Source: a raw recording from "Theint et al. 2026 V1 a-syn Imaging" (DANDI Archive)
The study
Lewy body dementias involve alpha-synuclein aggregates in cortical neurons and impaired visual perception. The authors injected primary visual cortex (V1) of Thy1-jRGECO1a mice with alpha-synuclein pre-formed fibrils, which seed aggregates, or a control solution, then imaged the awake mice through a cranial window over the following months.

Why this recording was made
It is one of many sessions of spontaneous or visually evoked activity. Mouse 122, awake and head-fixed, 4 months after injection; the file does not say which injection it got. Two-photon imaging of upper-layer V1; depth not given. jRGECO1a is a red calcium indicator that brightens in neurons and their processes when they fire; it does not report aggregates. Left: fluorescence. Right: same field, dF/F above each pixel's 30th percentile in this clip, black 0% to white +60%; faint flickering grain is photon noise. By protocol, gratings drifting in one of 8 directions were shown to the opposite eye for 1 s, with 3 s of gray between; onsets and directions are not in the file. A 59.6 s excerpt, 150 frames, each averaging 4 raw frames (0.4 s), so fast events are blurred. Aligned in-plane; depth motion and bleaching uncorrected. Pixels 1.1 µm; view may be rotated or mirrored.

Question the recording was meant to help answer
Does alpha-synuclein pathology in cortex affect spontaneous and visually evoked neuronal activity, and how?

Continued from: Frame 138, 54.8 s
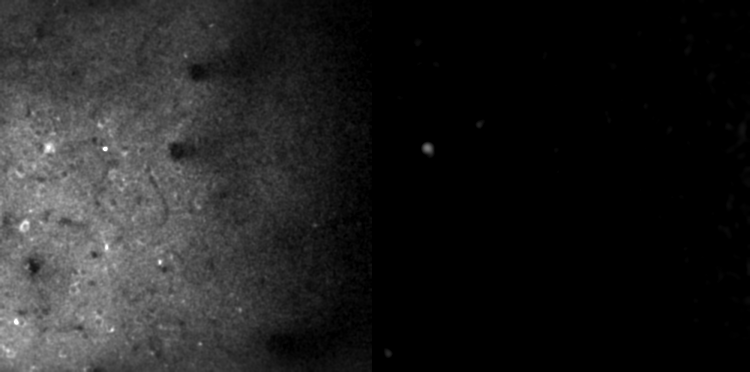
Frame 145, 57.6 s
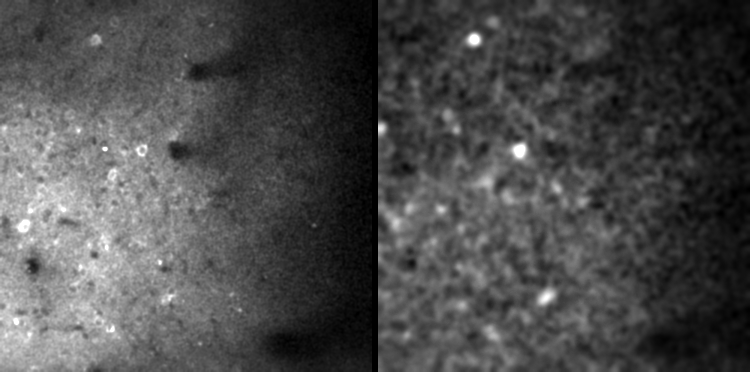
The patch stays in its longest, deepest low for over a second, then enters a new shared rise with strong somatic signals. From 54.8 to 56.0 s fluorescence sits below baseline, reaching about 17% below at 55.6 s. Small holes, puncta and the capillary-like gap keep their usual sharpness, so the tissue was probably not held at another depth; shared activity itself was probably suppressed, perhaps by inhibition or by falling arousal. The upper soma fades by 55.6 s and brightens again at 56.0 s, apparently a second burst.

By 56.8 s neuropil recovers and an upper pair brightens with rings. One member drops out at 57.2 s and returns very strongly at 57.6 s, while the other fades step by step, so the two neurons fire independently. The strong neuron beside the lower vessel at 57.6 s is the one that joined the rises of 25.6, 29.6, 38.0 and 49.6–50.4 s, so it is probably driven by whatever recurs with each cycle. Neuropil reaches about 18%, matching the highest earlier rise.

The rise lies on the 4 s phase of 53.6 s and earlier peaks. The low bottoms near 55.6 s, so 54.8 s marked its onset.

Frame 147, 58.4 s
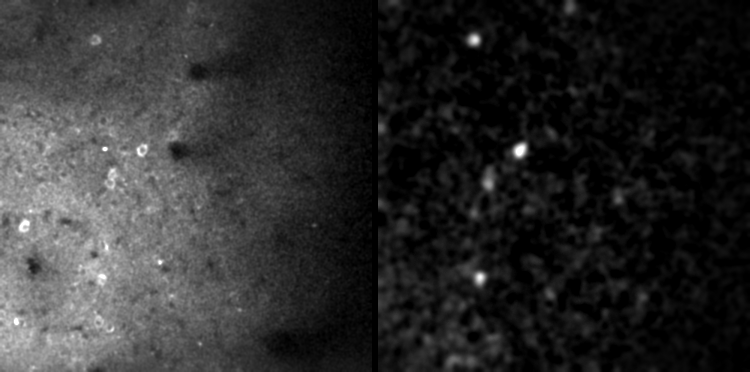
The network's shared activity falls away while a few neurons stay active. At 58.0 s neuropil is already easing when one of two stacked neurons below the cell beside the lower vessel brightens sharply, and a lower soma lights up with its ring. By 58.4 s the stacked neuron has dimmed although both rings remain, which fits a short burst followed by calcium clearance. The lower soma strengthens further as the neuropil falls, so it is firing against the trend. The upper soma peaks at 58.0 s and weakens, its ring still visible. The vessel-side neuron stays almost equally bright from 57.6 to 58.4 s; because this sensor's signal halves in a fraction of a second, that implies sustained firing.

Neuropil drops to near baseline in the final 0.4 s, most probably because shared input ends. Holes and larger rings remain in place, so a move to another plane is not needed. The fall lies on the 4 s phase of the 10.4 and 42.4 s drops, again favouring a stimulus-linked cycle, without separating visual drive from stimulus-linked arousal.

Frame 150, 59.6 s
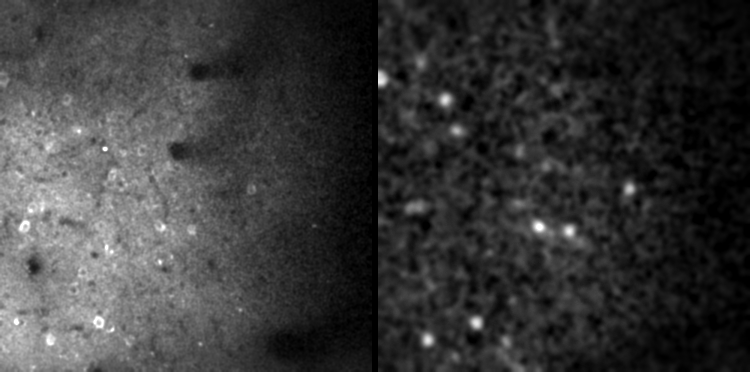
The network drops into a brief silence, then a different set of neurons becomes active as the neuropil recovers. The 58.4 s fall was only the start: by 58.8 s nearly the whole patch is about 10% below baseline, much as at 54.8 s and again with fine tissue structure in place, so shared activity has probably been withdrawn or suppressed. The vessel-side neuron dims sharply by 58.8 s but keeps a faint ring through 59.6 s, as expected once it stops firing and clears its calcium. At 59.2 s the upper soma that lit up in the silences of 7.2, 15.2 and 54.8–56.0 s does so again, which makes a preference for this part of the cycle more credible.

By 59.6 s neuropil has risen to about 10%, probably renewed synaptic and dendritic activity. A lower soma, the one that burst at 36.0 s, brightens strongly with its ring, as do a central pair and a dim-side cell.

The low fits the 4 s series; the rise comes earlier than most and may be spontaneous. Without onsets or injection identity, this clip cannot show a pathology effect.

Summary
Upper-layer V1 pyramidal neurons fire when thalamic and recurrent excitation outweighs inhibition. Spikes admit calcium, jRGECO1a brightens, and the signal decays within a few tenths of a second as calcium is cleared (PMC6181368). Here firing was sparse and passed from cell to cell, against neuropil that rose and fell across the whole patch on a 4 s cycle. Averaged over the clip, fluorescence stood about 10% above baseline at the peak of the cycle and 4% below it about a second later, with this order in 14 of 15 cycles. Rises came at 1.6, 5.2, 9.6, 13.6, 16.8, 22.0, 25.6, 29.6, 34.0, 41.6, 45.6, 50.0, 53.6 and 57.6 s. Deep lows came at 6.8, 10.8, 14.8, 18.8, 42.8, 50.8, 54.8–56.0 and 58.8 s; the cycle was irregular near 32–40 s. Different neurons stood out in successive rises, but some recurred: a cell beside the lower vessel joined many rises, a lower pair fired together at 0.4–1.2 s and 38.8–41.2 s, and one central cell fired for over two seconds from 32.4 s. The abrupt falls were not shifts in depth: small dark structures kept their sharpness and bright puncta did not dim with the neuropil. Shifts of a micron or two cannot be excluded.

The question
This movie does not answer whether alpha-synuclein pathology alters activity. The injection is unknown, aggregates are not visible, and one session offers no matched control. It does show that V1 in this mouse was not silenced at four months: neurons fired brief bursts (12.0–12.8 and 35.6–36.4 s) and the population probably responded to the gratings. The same 4 s rhythm appears in another grating clip from this mouse and in two of three from other mice, but not in this mouse's black-screen clip at eight months. That points to the stimulus, though without onsets visual drive cannot be separated from arousal or movement locked to it. Nothing resembles a sustained, patch-wide seizure-like discharge, but normal activity levels cannot be judged from this clip. In other work, seeded somatosensory cortex became hyperreactive (PMC8643497), so response size, not only its presence, should be compared between groups.

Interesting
1. Somata and neuropil often dissociate: one cell fires over quiet neuropil at 12.4 s, while neuropil is raised with few sharp somata at 22.0 s. This could mean input that is mostly subthreshold for local cells, or activity in axons from elsewhere; V1 neuropil is known to follow gratings more reliably than somata (PMC5519560). Confidence is moderate, since out-of-focus cells add diffuse signal. Soma-targeted and axon-restricted indicators, imaged in several planes, would test it.

2. One upper soma lights up mainly in the silences (7.2, 15.2, 54.8–56.0 and 59.2 s), when the rest of the patch is lowest. It may respond to the end of the grating or be released from inhibition. Confidence is low to moderate, with few events and some deep lows without it. Stimulus times, face and running video would test it.

3. A few very bright cell-like rings and puncta persist from 0.0 to 59.6 s, and several puncta hardly change as the neuropil rises and falls. The puncta are probably lysosomes holding unresponsive indicator, known for jRGECO1a (PMC4846379); the rings could be strongly expressing or damaged cells. Their persistence is fairly certain, their identity is not. Spectral or lifetime imaging, then lysosomal and phospho-synuclein staining of the same cells, would test this.

